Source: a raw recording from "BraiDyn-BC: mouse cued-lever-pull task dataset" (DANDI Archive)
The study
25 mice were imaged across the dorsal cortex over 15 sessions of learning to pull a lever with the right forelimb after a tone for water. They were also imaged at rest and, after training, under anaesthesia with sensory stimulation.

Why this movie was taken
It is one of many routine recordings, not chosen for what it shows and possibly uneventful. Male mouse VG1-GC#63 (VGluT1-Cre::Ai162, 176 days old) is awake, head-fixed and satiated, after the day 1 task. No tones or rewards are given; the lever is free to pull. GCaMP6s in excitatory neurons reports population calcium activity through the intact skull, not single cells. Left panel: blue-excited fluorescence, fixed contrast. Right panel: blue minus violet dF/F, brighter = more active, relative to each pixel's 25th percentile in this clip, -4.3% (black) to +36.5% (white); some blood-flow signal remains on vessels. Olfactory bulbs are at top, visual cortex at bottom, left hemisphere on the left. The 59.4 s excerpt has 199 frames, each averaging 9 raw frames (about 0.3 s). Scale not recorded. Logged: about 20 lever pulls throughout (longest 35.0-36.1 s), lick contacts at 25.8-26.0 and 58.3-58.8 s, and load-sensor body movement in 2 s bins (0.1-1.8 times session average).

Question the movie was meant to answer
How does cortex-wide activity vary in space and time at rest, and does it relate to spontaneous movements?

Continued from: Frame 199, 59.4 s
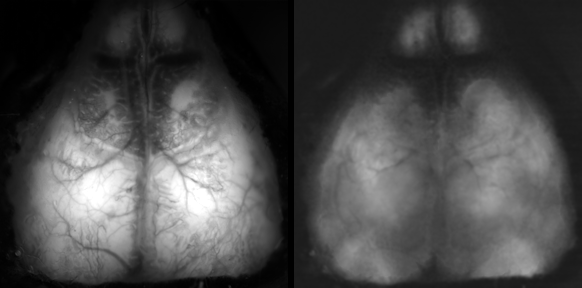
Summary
Excitatory neurons across the dorsal cortex alternated between shared quiet phases and brief bilateral bursts. GCaMP6s reports their pooled calcium, shaped by recurrent, callosal and thalamic input. From weak frontolateral activity at 0.0 s, about 22 broad bursts followed, 0.9 to 4.5 s apart (for example 0.6, 2.7, 6.6, 10.5, 15.0, 18.0, 28.2, 40.5, 46.8 and 55.5 s). Most rose within one or two 0.3 s frames, lasted about 0.65 s at half height and often ended below baseline. Afterhyperpolarization, synaptic depression or inhibition could end the firing, with blood absorption deepening the troughs.

Frontal cortex often recovered first and visual cortex later (6.3-6.6, 17.4-18.0 s), but the posterior-medial event at 31.2 s breaks that order. Some events stayed mainly frontolateral (21.3, 29.4, 44.4 s), and the hemispheres sometimes differed (40.2, 42.6 s). Regional excitability or input therefore shaped a shared drive. The clip ended with a slower rise into sustained, broad activity around pulling and licking (58.2-59.4 s).

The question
The movie largely answers it for lever pulls. Of 20 logged pulls, 18 began within 0.45 s of an abrupt frontal surge; shifting the pull times around the clip gives 41% on average and never more than 70%. The longest pulls (3.8-4.3, 25.3-26.0, 35.0-36.1 s) came with motor-dominated activity, whereas a brief pull at 38.4 s came with a visual-dominated burst. Activity was bilateral, so it was not simply left forelimb command.

The link is not exclusive: seven of the 22 bursts (2.7, 15.0, 19.8, 28.2, 43.2, 45.9, 46.8 s) had no pull, most of them with below-average body movement. Averaged cortical activity was only weakly and not significantly related to the 2 s body-movement trace. Frontal activity sometimes preceded a pull (6.0-6.3, 17.1-17.4 s), but usually 0.3 s frames cannot say whether movement drove the burst or the burst drove the movement.

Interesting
1. The bursts could be interictal-like discharges that sometimes jerk the forelimb, or movement and arousal responses. Their rate (0.37 per second) and size match epileptiform events in other GCaMP6 lines, but those are typically absent from visual cortex, lacked obvious behavioural signs and were not found in VGluT1-Cre mice with another GCaMP6 reporter (PMC5604087). The same mouse shows similar abrupt, pull-linked bursts in a task six days later; of two other resting mice of this genotype, one shows smaller, less frequent brief peaks and the other mostly slow changes. I am unsure. Simultaneous local field potentials, forelimb electromyography and facial video would separate these.

2. The olfactory bulbs typically peaked about 0.6 s after cortex, and over 2 s bins their signal followed body movement closely (rank correlation 0.76, and about 0.8 in the two other resting mice). Movement-linked sniffing or arousal is a likely guess. Recording respiration, then blocking nasal airflow or cortical feedback, would test it.

3. Paired medial parietal zones responded weakly at 15.0 s and were suppressed at 46.5 s, yet joined fully at 6.6, 10.5 and 59.4 s. The same neurons gave a larger signal in other bursts, which argues against camera saturation. Their high resting fluorescence lowers dF/F, but the variation between events suggests changing input or inhibition, with moderate confidence. Laminar recordings could test this.

